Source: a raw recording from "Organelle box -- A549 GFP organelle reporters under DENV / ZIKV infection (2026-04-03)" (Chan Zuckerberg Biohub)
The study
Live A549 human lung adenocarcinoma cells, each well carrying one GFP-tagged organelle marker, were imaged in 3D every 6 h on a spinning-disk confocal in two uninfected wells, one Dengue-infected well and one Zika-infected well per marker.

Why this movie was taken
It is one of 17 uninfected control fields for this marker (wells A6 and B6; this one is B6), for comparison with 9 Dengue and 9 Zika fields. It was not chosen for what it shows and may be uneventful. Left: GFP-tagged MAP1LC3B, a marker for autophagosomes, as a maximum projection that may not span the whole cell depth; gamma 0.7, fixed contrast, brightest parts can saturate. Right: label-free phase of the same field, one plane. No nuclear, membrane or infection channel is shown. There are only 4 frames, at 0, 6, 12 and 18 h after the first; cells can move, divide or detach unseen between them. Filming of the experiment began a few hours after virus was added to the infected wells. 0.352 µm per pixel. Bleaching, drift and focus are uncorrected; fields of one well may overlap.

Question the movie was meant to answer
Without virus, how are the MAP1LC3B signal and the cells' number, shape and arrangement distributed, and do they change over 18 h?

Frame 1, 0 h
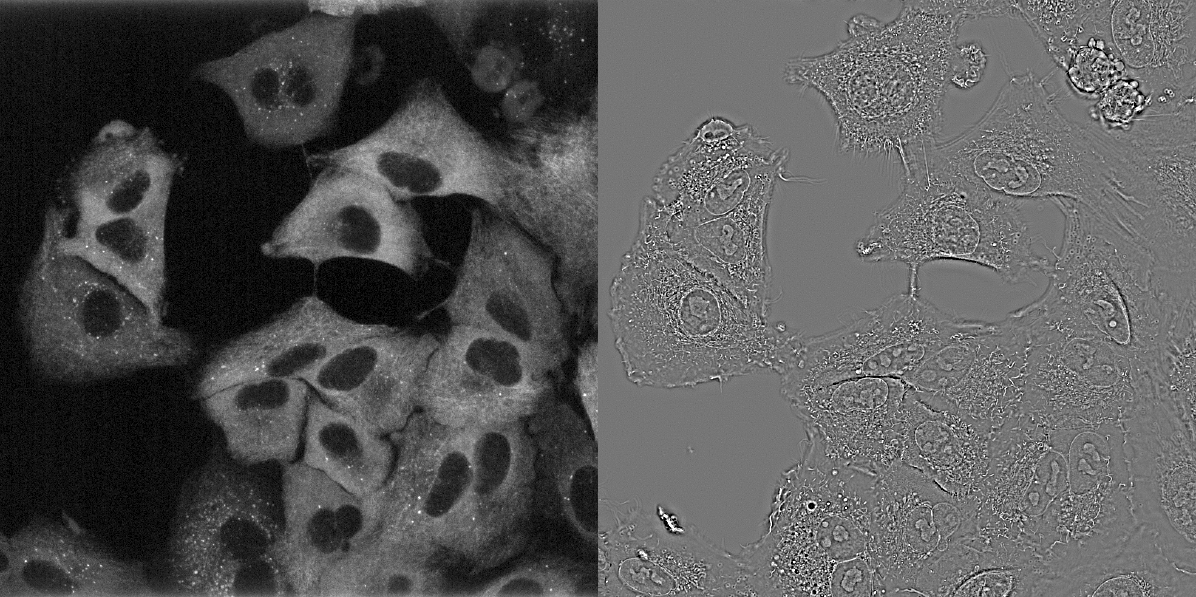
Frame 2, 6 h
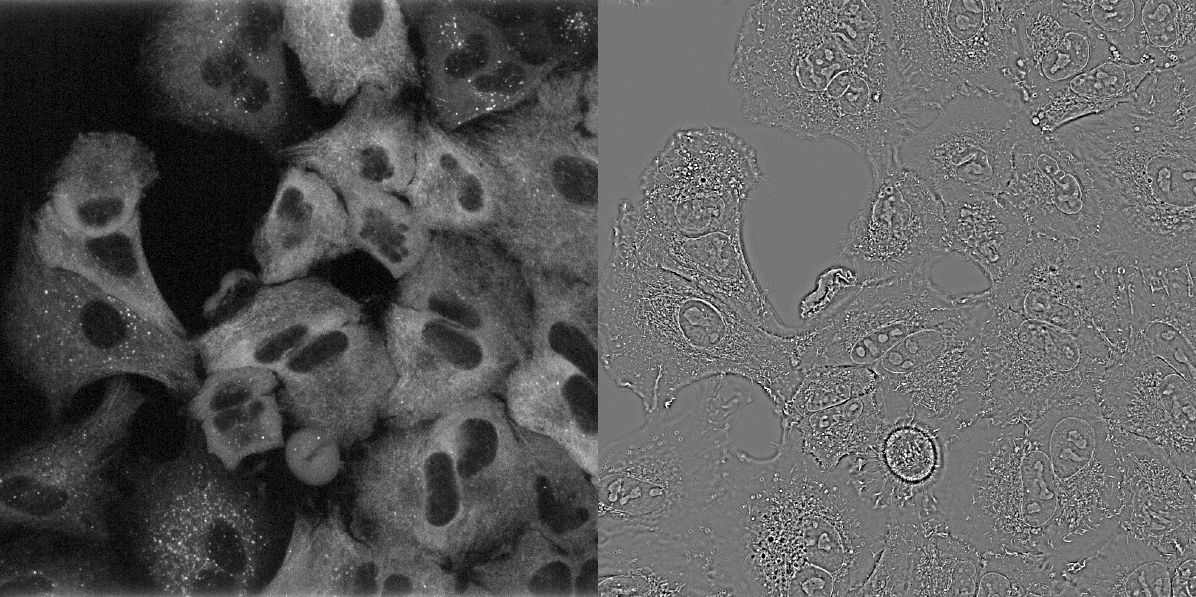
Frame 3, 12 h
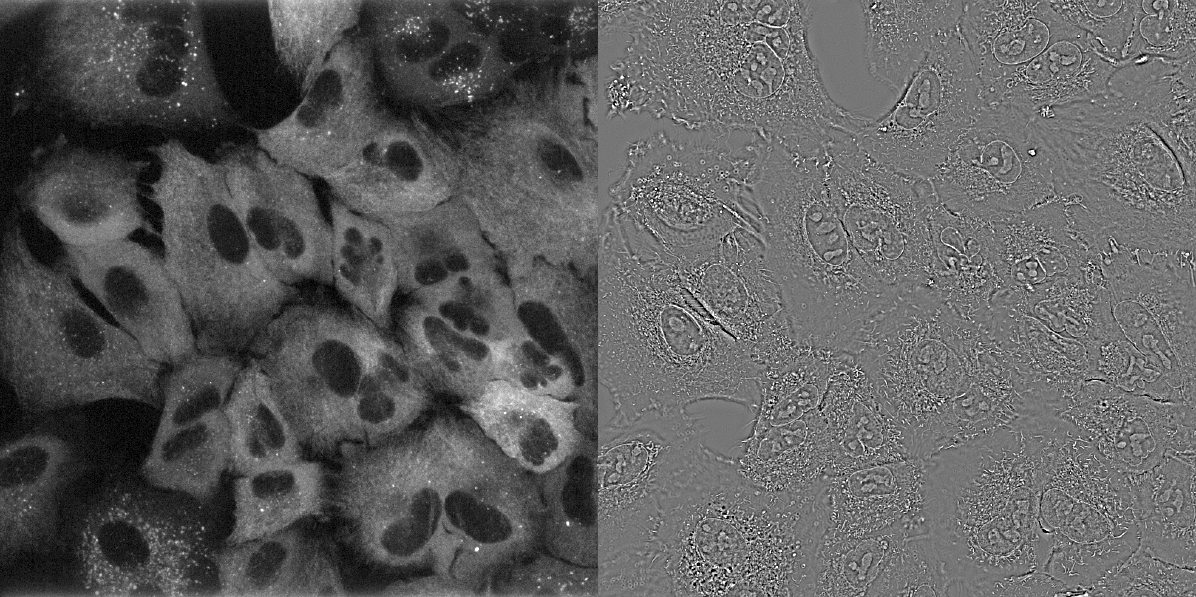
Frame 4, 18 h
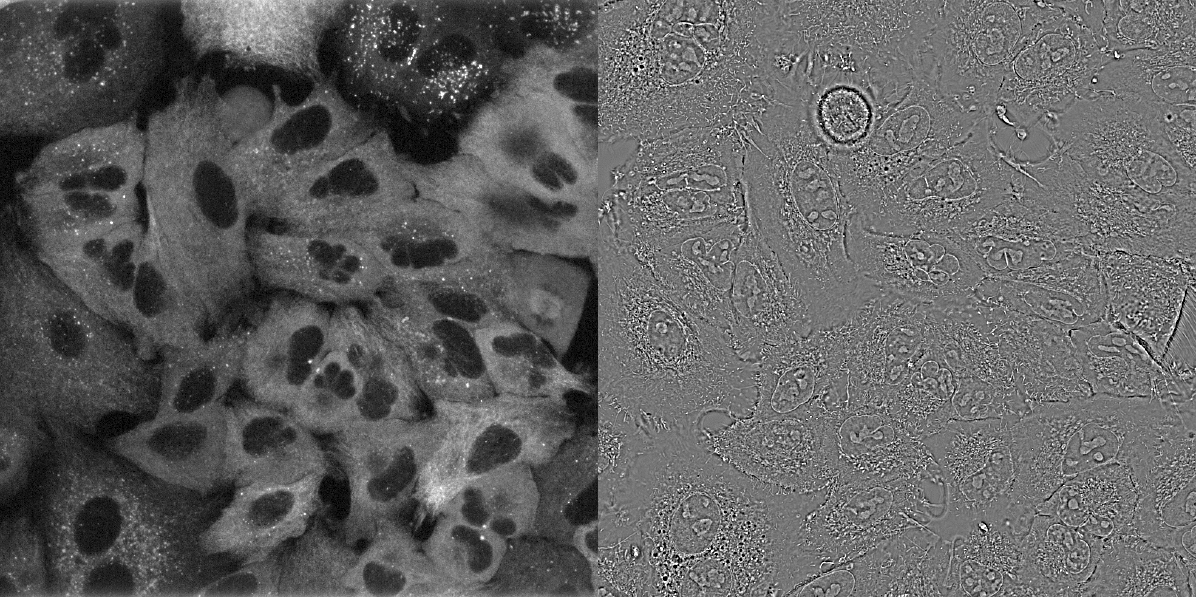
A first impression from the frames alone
One uninfected cell accumulates LC3B puncta in each successive frame while nearby cells stay diffuse. Seen: this cell has large puncta beside both nuclei at 6 h, dense bright clusters at 12 h, and more and brighter clusters at 18 h, over a dim haze. The bright cell facing it stays almost free of puncta. Known: LC3B puncta build up when autophagosomes form faster or clear more slowly, and functional acid lysosomes quench GFP. Inference: a steady build-up lasting about 12 h fits slowed clearance or poorly acidified lysosomes in one cell better than a brief burst of formation. This cell supplies much of the field's late rise in puncta, so a single cell can imitate an infection phenotype in a per-field average.

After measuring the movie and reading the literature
Uninfected cell's autophagy-marker dots jump late
In one virus-free field, a single dim cell with two nuclei gained many bright autophagy-marker dots, nearly all of the added light coming between 12 and 18 hours, and it supplied most of that field's rise in dot signal over those 6 hours; the cause was not tested.

What cannot be tested comes first. One green channel in maximum projection, at three times for this cell, has no measure of flux, lysosomal pH or depth. The cause of the puncta is therefore open.

The first reader said that a dim two-nucleus cell in an uninfected field gains LC3B puncta in each frame while neighbours stay diffuse. The cell is followed from 6 to 18 h by its nuclei. Its spot count rises at both steps, 20, 31 and 72, where the inverted image gives 0, 0 and 2. Its spot light does not: it is level or slightly lower at 12 h, depending on threshold and outline, then jumps 4- to 7-fold by 18 h. So this is a late jump and not a steady build-up, which removes the premise for preferring slowed clearance.

It is also not the only cell. Of four dim cells outlined here, two gain spot light from 12 to 18 h and two lose it; the upper-right neighbour gains spots at every step. The bright facing cell lacks strong puncta, and pasted puncta show that its haze would not hide them, but it has some weak ones.

The claim about field averages holds with a range. This cell gives 82% of the field's 12-18 h rise in spot light (54-95% over the settings tried) and 60% of the 6-18 h rise (39-68%). The rest of the field rose too. Whether this would imitate an infection effect was not tested against the infected wells.

Repeats are limited. In one of five other movies, from the same well, three of three measured cells end with more spot light, but only one rises at every step and identities are by eye. That is not an independent replicate. Dim punctate cells without a clear rise occur in the other uninfected well. Dim areas do not in general hold more puncta.

Projection could contribute. The cell spread while its haze thinned, and an adjacent cell rose at the same time. Constant puncta width and falling cells elsewhere exclude a field-wide change of focus or gain, not a local one.

The nearest paper opened measures single A549 cells but reports group means with treatments. Another notes that EGFP still glows weakly in mildly acid compartments. Basal variation in LC3 puncta is ordinary; what is left is one untreated cell with a late jump. The use of this result is practical: report per-cell distributions, and check the z-stack, an unlabelled well and tandem LC3 with bafilomycin.

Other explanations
1. Slowed clearance or poorly acidic lysosomes: fits larger, brighter clusters (ten brightest peaks per disc 176-193, then 162-237, then 319-358). Against: flat 6-12 h. No flux or pH measurement. About 0.3 as the driver.
2. A recent rise in formation: fits the late jump. Untested; three levels 6 h apart cannot separate it from 1. About 0.3 as the driver.
3. Autofluorescent or lysosomal granules in cells with little reporter: the cells are dim, some in uninfected2_0 nearly haze-free, and there is no unlabelled control. Against: a several-fold rise in 6 h is fast for lipofuscin (inference). About 0.15.
4. Projection or local depth: the maximum projection may not span the cell. This cell's outline grew from 1,182 to 1,710 square micrometres as haze fell from 136 to 101, so it may have flattened into the imaged depth, and the adjacent upper-right cell also rose 2.9-fold from 12 to 18 h. Against: puncta width is unchanged (sigma 0.65-0.71 px), peaks brightened, and other cells fell. A field-wide focus or gain change is excluded; a local one is not. About 0.15 as the main cause.
5. A different cell at 18 h: nuclei, position and haze agree. About 0.05.

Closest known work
PMC10373127 (opened, selected passages) is nearest: autophagic activity in live single A549 cells over 24 h by DAPRed, checked with LC3B reporters. Same line and single-cell fluorescence. Differs: group means of 24-33 cells under rapamycin or nanoparticles, with controls described as a baseline. What is left as new is only an untreated cell followed over 12 h with a late jump, n = 1.
PMC4207750 (opened, selected passages): a few green puncta under nutrient-rich conditions, more with starvation; EGFP still fluoresces weakly near pH 6, and green puncta partly include autolysosomes. Different cells (Huh7.5.1), no long tracking.
PMC11754400 (abstract only): small-cell lung cancer subpopulations with different autophagic flux. Related idea, different cells and method.

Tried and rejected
Dim regions hold more puncta, by 28-px tiles: came out against. Rank correlation of haze with spots is -0.01 to 0.15 in the main movie and 0.18 to 0.46 in the others, where brighter tiles hold more spots; noise and texture contribute.
Dengue field as a clear repeat: withdrawn. The one cell matched by position gives about 29.9k, 25.1k, 29.4k, 42.8k; other cells there look more punctate later, by eye only.
'No dim punctate cells in the other uninfected well': rejected. uninfected1_5 has some at the right in frames 2-4, without a clear rise.
Scan smear at 18 h: not found in this cell (sigma 0.70 in both directions).
Haze consumed by puncta: haze times area is about 161k, 166k, 173k, so no loss seen; approximate in a projection.
Automatic cluster finder: also marks textured bright cells, so not used to compare infected with uninfected.

